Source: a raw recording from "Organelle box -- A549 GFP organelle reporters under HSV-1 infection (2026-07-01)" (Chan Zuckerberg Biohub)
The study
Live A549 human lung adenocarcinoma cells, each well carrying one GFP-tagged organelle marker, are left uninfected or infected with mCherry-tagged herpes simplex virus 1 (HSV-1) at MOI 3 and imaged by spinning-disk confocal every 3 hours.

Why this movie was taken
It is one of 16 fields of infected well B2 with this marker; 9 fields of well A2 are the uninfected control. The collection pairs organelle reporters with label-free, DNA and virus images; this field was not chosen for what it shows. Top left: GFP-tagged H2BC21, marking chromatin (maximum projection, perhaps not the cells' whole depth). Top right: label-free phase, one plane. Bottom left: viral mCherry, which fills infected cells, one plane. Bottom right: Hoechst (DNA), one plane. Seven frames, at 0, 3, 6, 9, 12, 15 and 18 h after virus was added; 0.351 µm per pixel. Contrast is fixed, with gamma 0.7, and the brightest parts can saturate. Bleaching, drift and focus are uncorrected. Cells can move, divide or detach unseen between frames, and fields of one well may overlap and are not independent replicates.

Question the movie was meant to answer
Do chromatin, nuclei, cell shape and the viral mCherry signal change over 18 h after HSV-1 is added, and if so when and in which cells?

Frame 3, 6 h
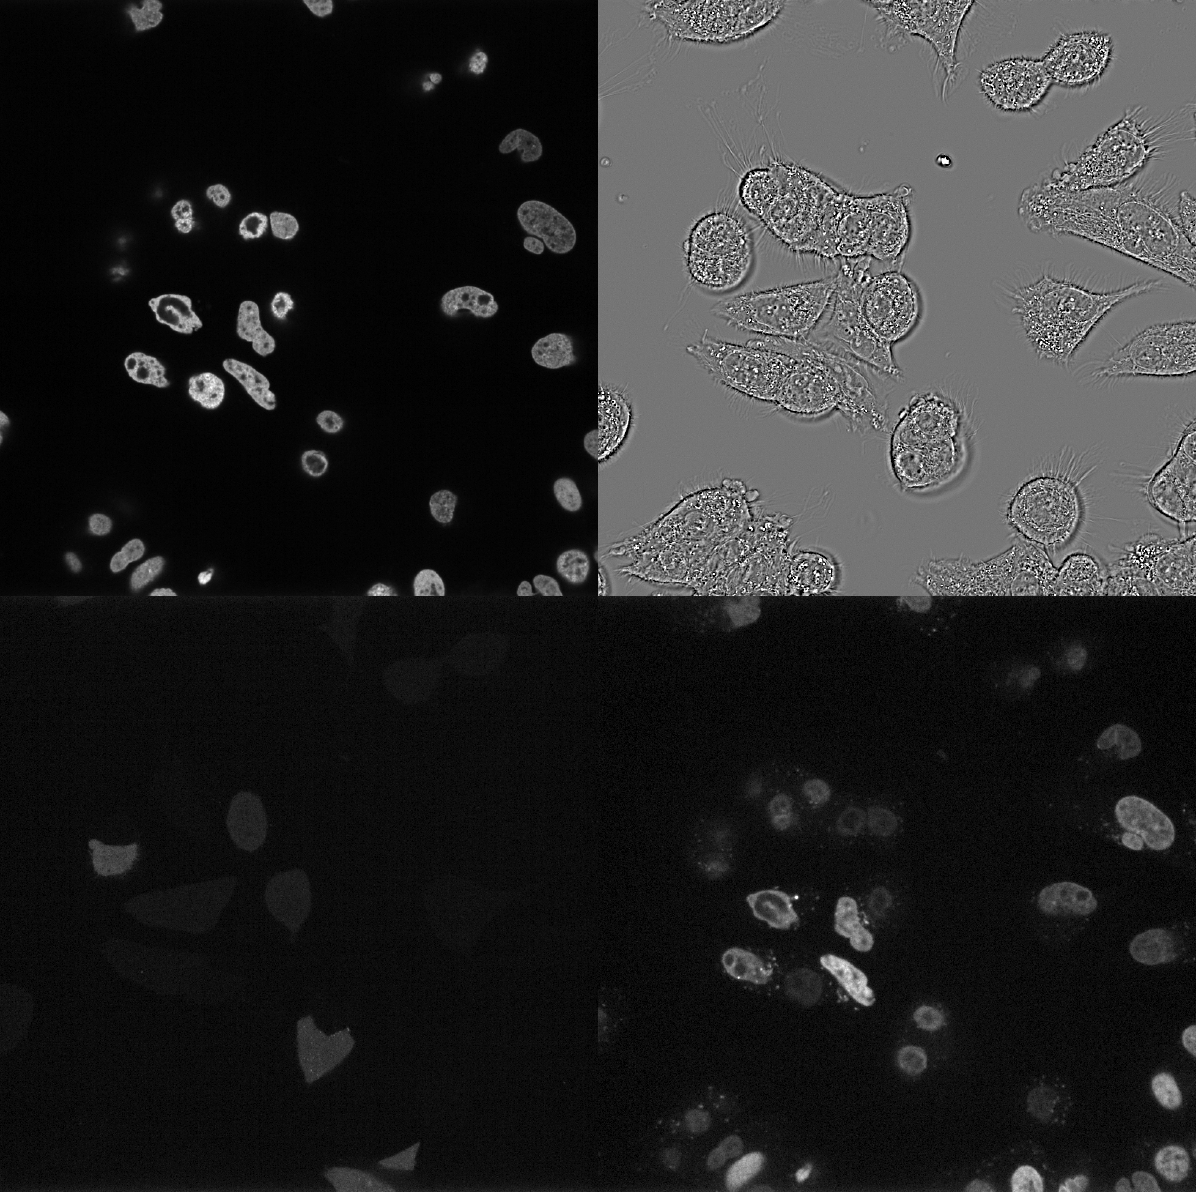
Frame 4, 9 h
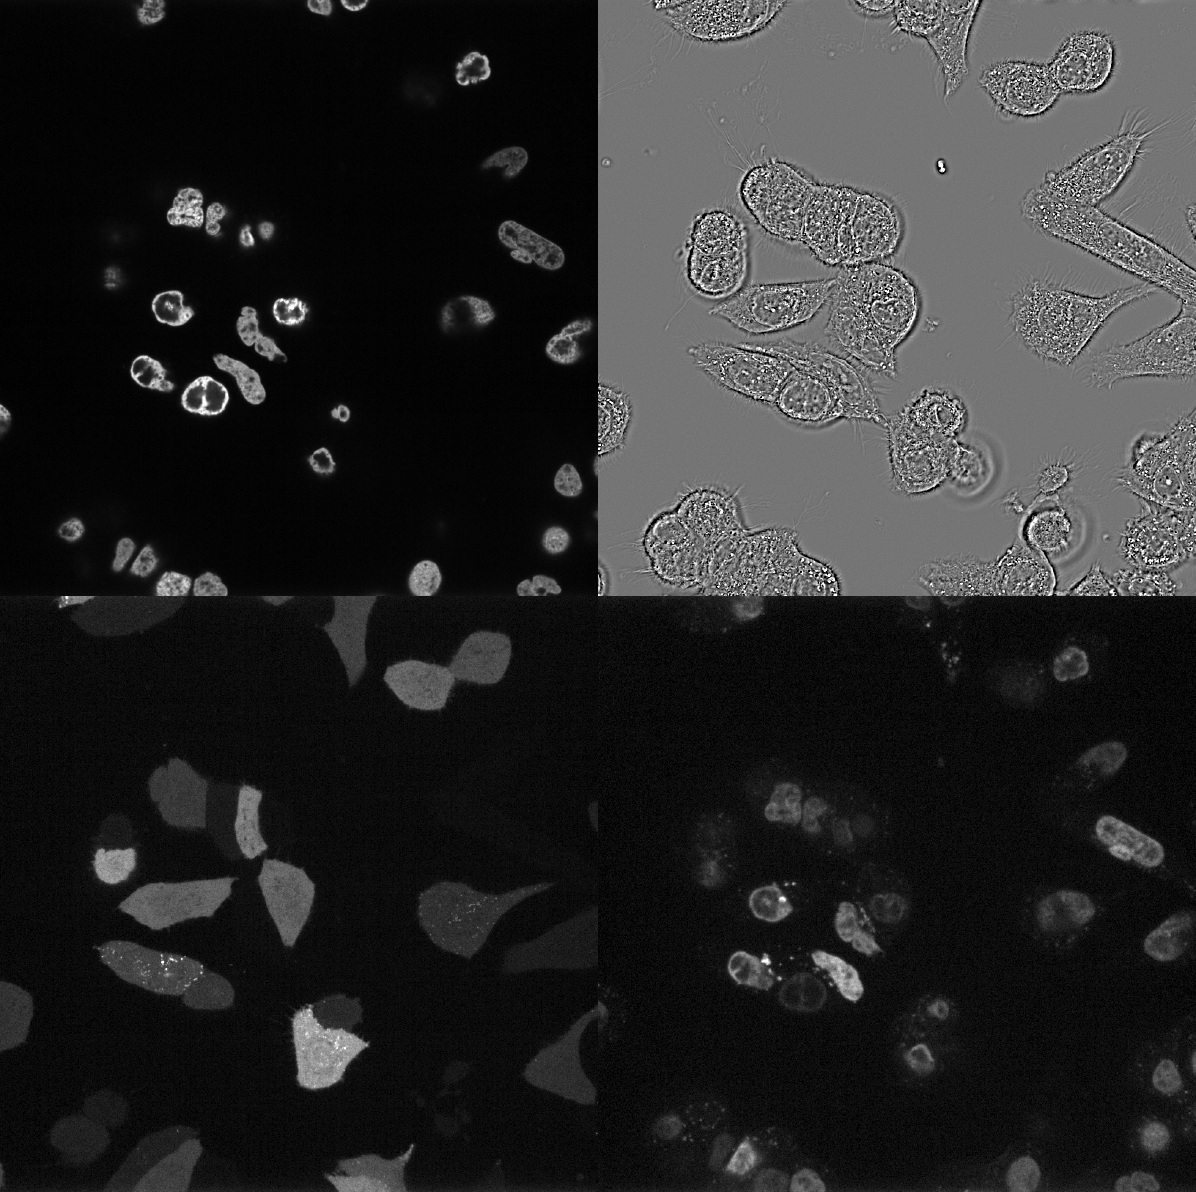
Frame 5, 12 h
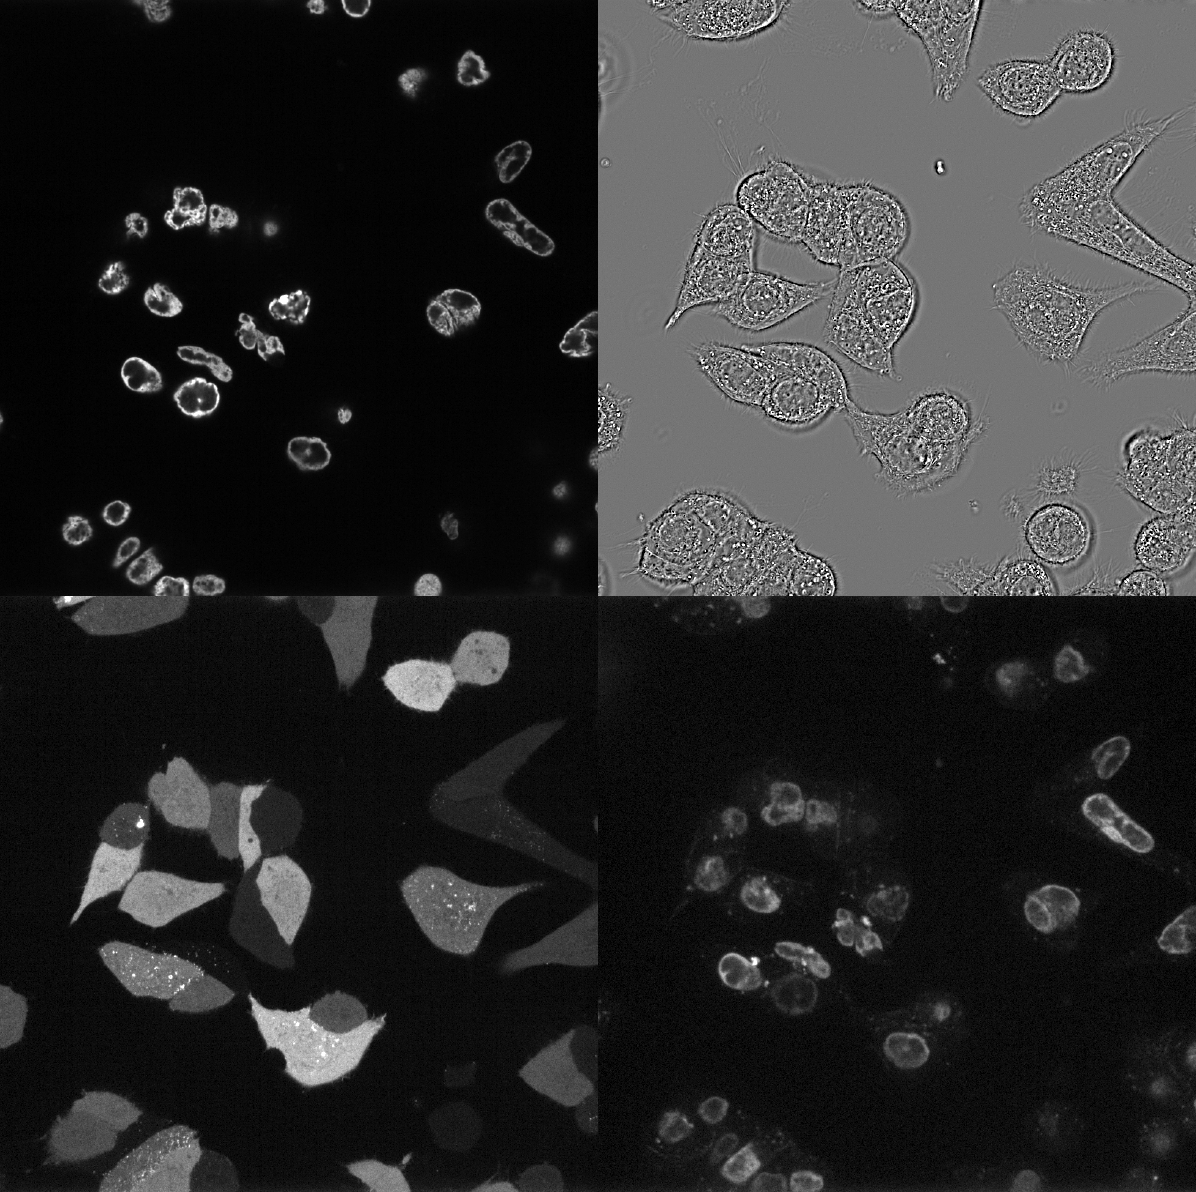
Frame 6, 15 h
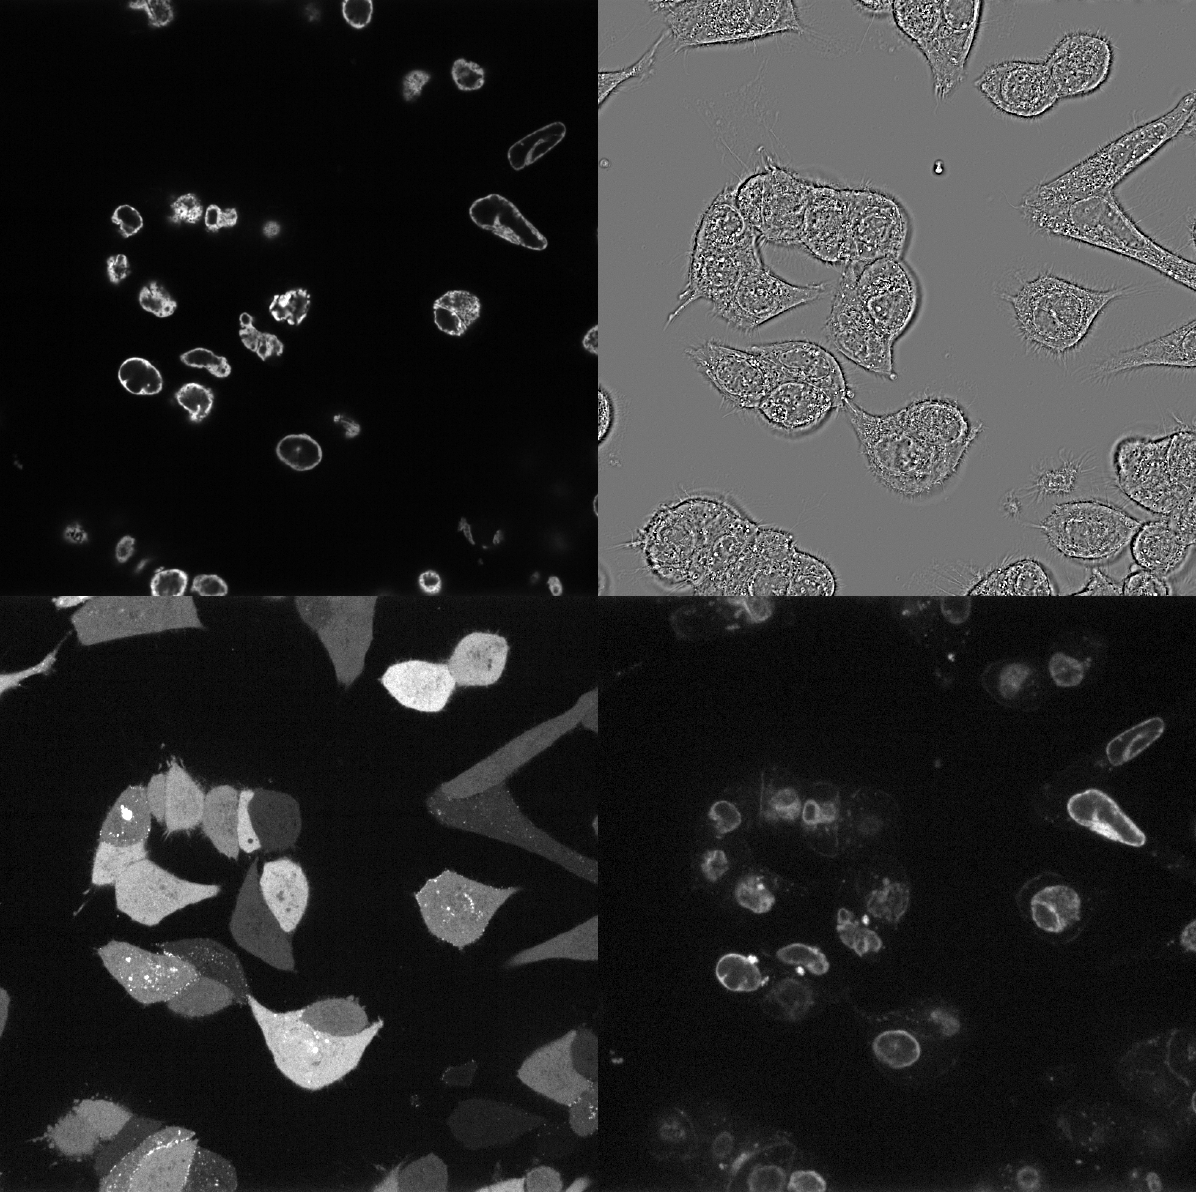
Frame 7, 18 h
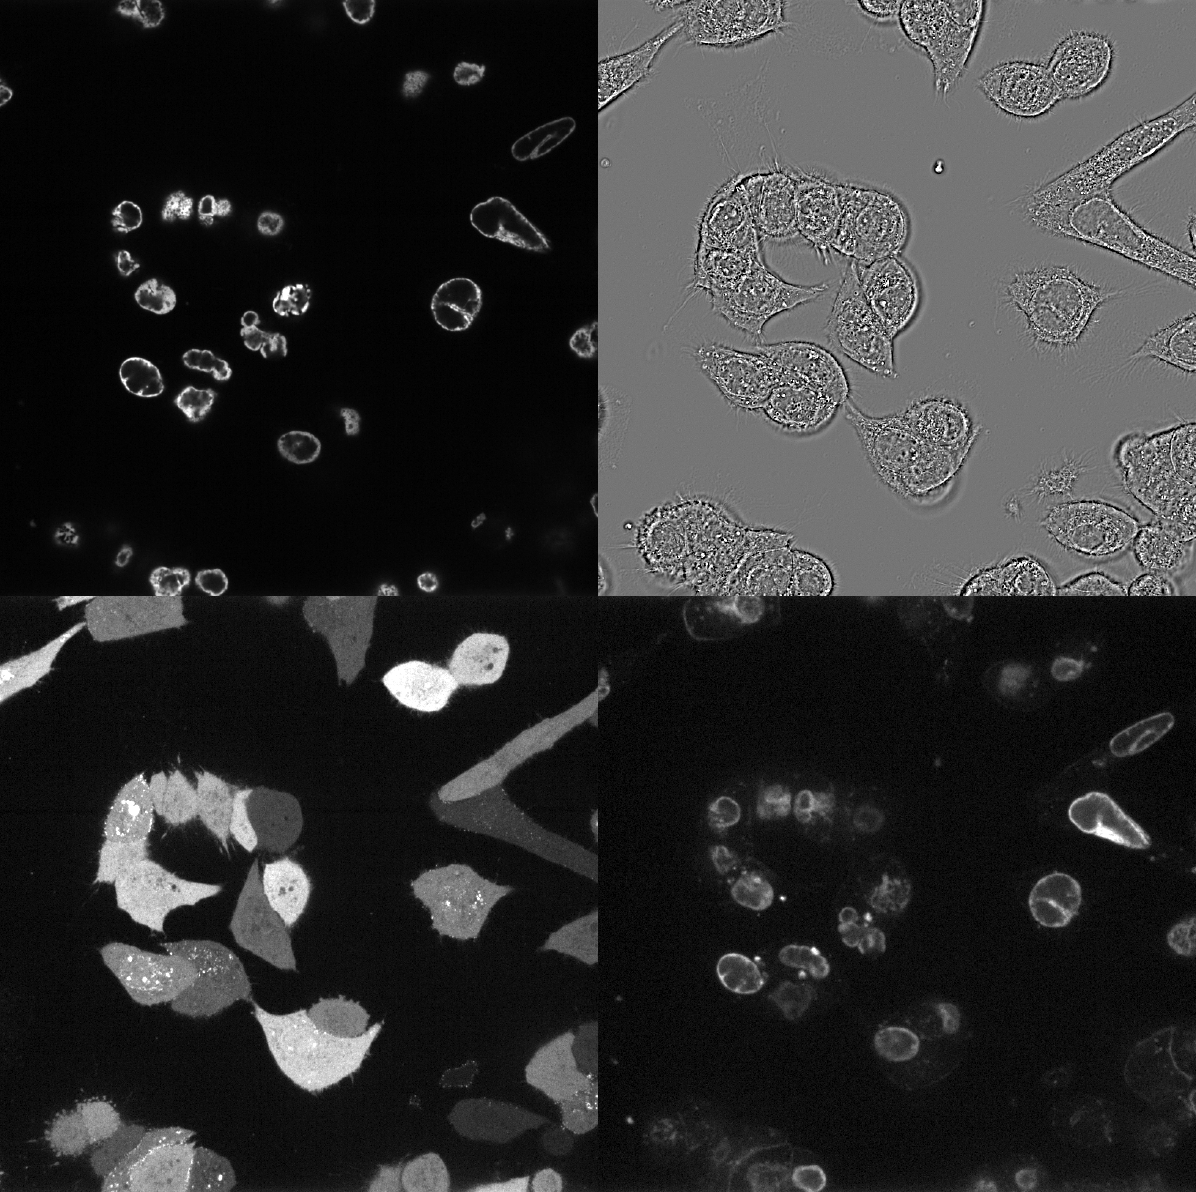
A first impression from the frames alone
Fully hollowed nuclei in cells with very little viral mCherry. Seen: both nuclei are filled at 9 h. By 12 h they are H2B and Hoechst rims around hollow interiors, and they then enlarge, while mCherry is among the faintest in the field. One brightens by 18 h and the other stays faint. Known: replication compartments displace host chromatin to the nuclear edge. Inference: nuclear stage and reporter output are uncoupled, so reporter-based scoring would miss or mis-stage such cells. Slow maturation, few expressed genomes, or dilution of mCherry through a thin spread cell in one plane could all contribute.

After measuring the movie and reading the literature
Hollow nuclei appear while viral red is faint
Two herpes-infected lung cells emptied the centres of their nuclei while showing little red viral signal, and this is not exceptional: in 27 of 43 tracked infected cells the red was barely detectable in the last image before the nucleus looked hollow.

HSV-1 replication compartments push host chromatin to the nuclear rim. The first reader saw two spread cells whose nuclei hollowed while mCherry was faint, and inferred that nuclear stage and reporter are uncoupled.

Three limits come first. No viral stain, genome count or volume-integrated mCherry exists here; frames are 3 h apart; all infected fields share one well. Cause is inferred.

The observation is real. From 9 to 12 h the H2B centre-to-rim ratio fell from 0.77 to 0.18 and from 0.66 to 0.15, and single-slice Hoechst agreed. A maximum projection would hide hollowing, not create it. Among 650 uninfected nucleus-frames one fell below 0.4, a prophase-like nucleus at the frame edge. mCherry was 52 and 43 at 12 h, 2nd and 3rd faintest of ten hollow nuclei in the field. By 18 h only the lower cell was still faint, at 100; the upper reached 306.

These cells are not exceptional at the hollowing step. In 27 of 43 clean tracks, mCherry was below 10 in the frame before hollowing; 25 of 41 without these two. Other cut-offs gave 23/37 to 29/46, and Hoechst alone 27/40 or 20/32. In the first hollow frame the two cells sit at percentiles 42 and 35. In 70 looser tracks, hollowing and reporter onset correlate (rho 0.61; median lag 0.4 h, SD 2.5 h). Thus the two events are loosely coupled.

Evidence against my reading is also clear. In 16 of 43 tracks mCherry came first, and fields ranged from 12/14 to 2/7 hollowing before detectable reporter. Hollowing time did not predict final mCherry (rho -0.11), so a pure time shift fails; the lower cell flattened at the 14th percentile. By 18 h hollowing degree and mCherry were unrelated (rho 0.02). Amplitude is therefore not set by nuclear stage, which keeps part of the first reader's inference: one mCherry threshold would mis-stage recently hollowed cells. Spread area may explain part of the lower cell's dimness, but area does not predict brightness generally.

Hollow nuclei with mCherry no brighter than 43 fell from 11 of 32 at 9 h to 0 of 58 at 18 h. One nucleus of 43 tracked stayed nearly dark after hollowing, in a crowded spot.

No paper accompanies the record. The nearest paper I opened, PMC5161387, links single-cell mCherry level to initiating genome number; PMC6832731 reports marginalisation concurrent with compartment growth. Only the cell-by-cell alignment of hollowing and reporter in these A549 cells was not found in print, and it is what those papers would predict.

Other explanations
1. Dilution in a large spread cell. Part-cause for the lower cell, about 35%. For: areas at percentiles 77-91 at 15-18 h; visible-area integral percentiles 67 (upper) and 34 (lower) at 18 h versus 44 and 10 by mean; both are cut by the frame edge, so these are minimum values. Against: at 12 h the integral hardly helps (16 and 17, versus 12 and 9 by mean), and area does not predict mean mCherry across hollow cells (rho +0.23, -0.07, -0.20; all p>0.05).
2. Few expressed genomes or low expression. About 40% for the lower cell's plateau. Published mCherry-genome correlation (PMC5161387); not testable here.
3. Reporter maturation or detection lag. About 50% as a part-cause of the faint frame around hollowing; cannot explain the plateau. Promoter is not in the record.
4. True uncoupling (replication with failed reporter). Under 5% for these two, since 2 of 2 express mCherry. One other nucleus of 43 tracks is a candidate (novel_case).
5. Imaging artefact. Projection: a maximum projection would fill hollow centres from chromatin above and below, so it can delay, not create, hollowing; the single Hoechst slice agrees. The single mCherry slice could under-sample a cell, but Hoechst shows both nuclei in focus. About 5%.
6. Non-viral chromatin change (mitosis, death). Under 3%: hollowing persists for three frames with mCherry; the single control hit is prophase-like and present in one frame.

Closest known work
Nearest opened: PMC5161387 (passages). Barcoded mCherry HSV-1; single-cell mCherry followed for 18 h, grouped by early brightness; level correlates with viral gene expression and number of genomes initiating replication. Same: wide single-cell range of mCherry. Differs: Vero/HFF/HeLa, CMV-driven nuclear mCherry, no chromatin readout in the passages read.
PMC6832731 (opened, passages): live H2B-ECFP or Hoechst with EYFP-ICP4; marginalisation concurrent with compartment growth, nuclei larger by 12 h. Differs: no comparison with a soluble reporter in the passages read.
PMC6570482 (opened, passages): ICP4-YFP timing and rate vary strongly between cells. Differs: fibroblasts, no chromatin geometry.
PMC10901367 (opened, passages): early-reporter onset poorly predicts late-reporter onset (R2 0.23, neurons). Differs: both readouts are reporters.
PMC7948757 (opened, passages): dual-reporter staging; stages co-exist. Differs: staged by reporters, not chromatin.
PMC10374626 (opened, passages): HSV-1 expression does not scale with cell size in HeLa.
PMC5378911, PMC5473834 (openings only): chromatin marginalisation.
Left as new: only the cell-by-cell alignment of H2B hollowing with reporter onset in A549, 43 tracks in one well.

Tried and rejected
- Ranking by clock time alone: replaced by alignment to each cell's hollowing frame.
- Area as the full cause: rejected.
- 'One common curve shifted in time': rejected as complete, because amplitude varies independently of hollowing time.
- First strip of the B_2_1 candidate used swapped coordinates; redone.
- My earlier statement of no hollow controls by the metric was too strong: 1 of 650, checked by eye.
- Loose tracks include crowded or defocused nuclei with lags from -6 to +8 h; clean tracks may still contain errors. The upper cell drops out of the strictest shape filter and the lower cell out of the Hoechst-only version.
- Volume-integrated mCherry is impossible with one slice; the area integral is coarse.
- Non-hollow bright nuclei (20 of 24 with ratio >0.7 at 18 h) would also argue for weak coupling; I did not verify how many are clumped or out of focus.

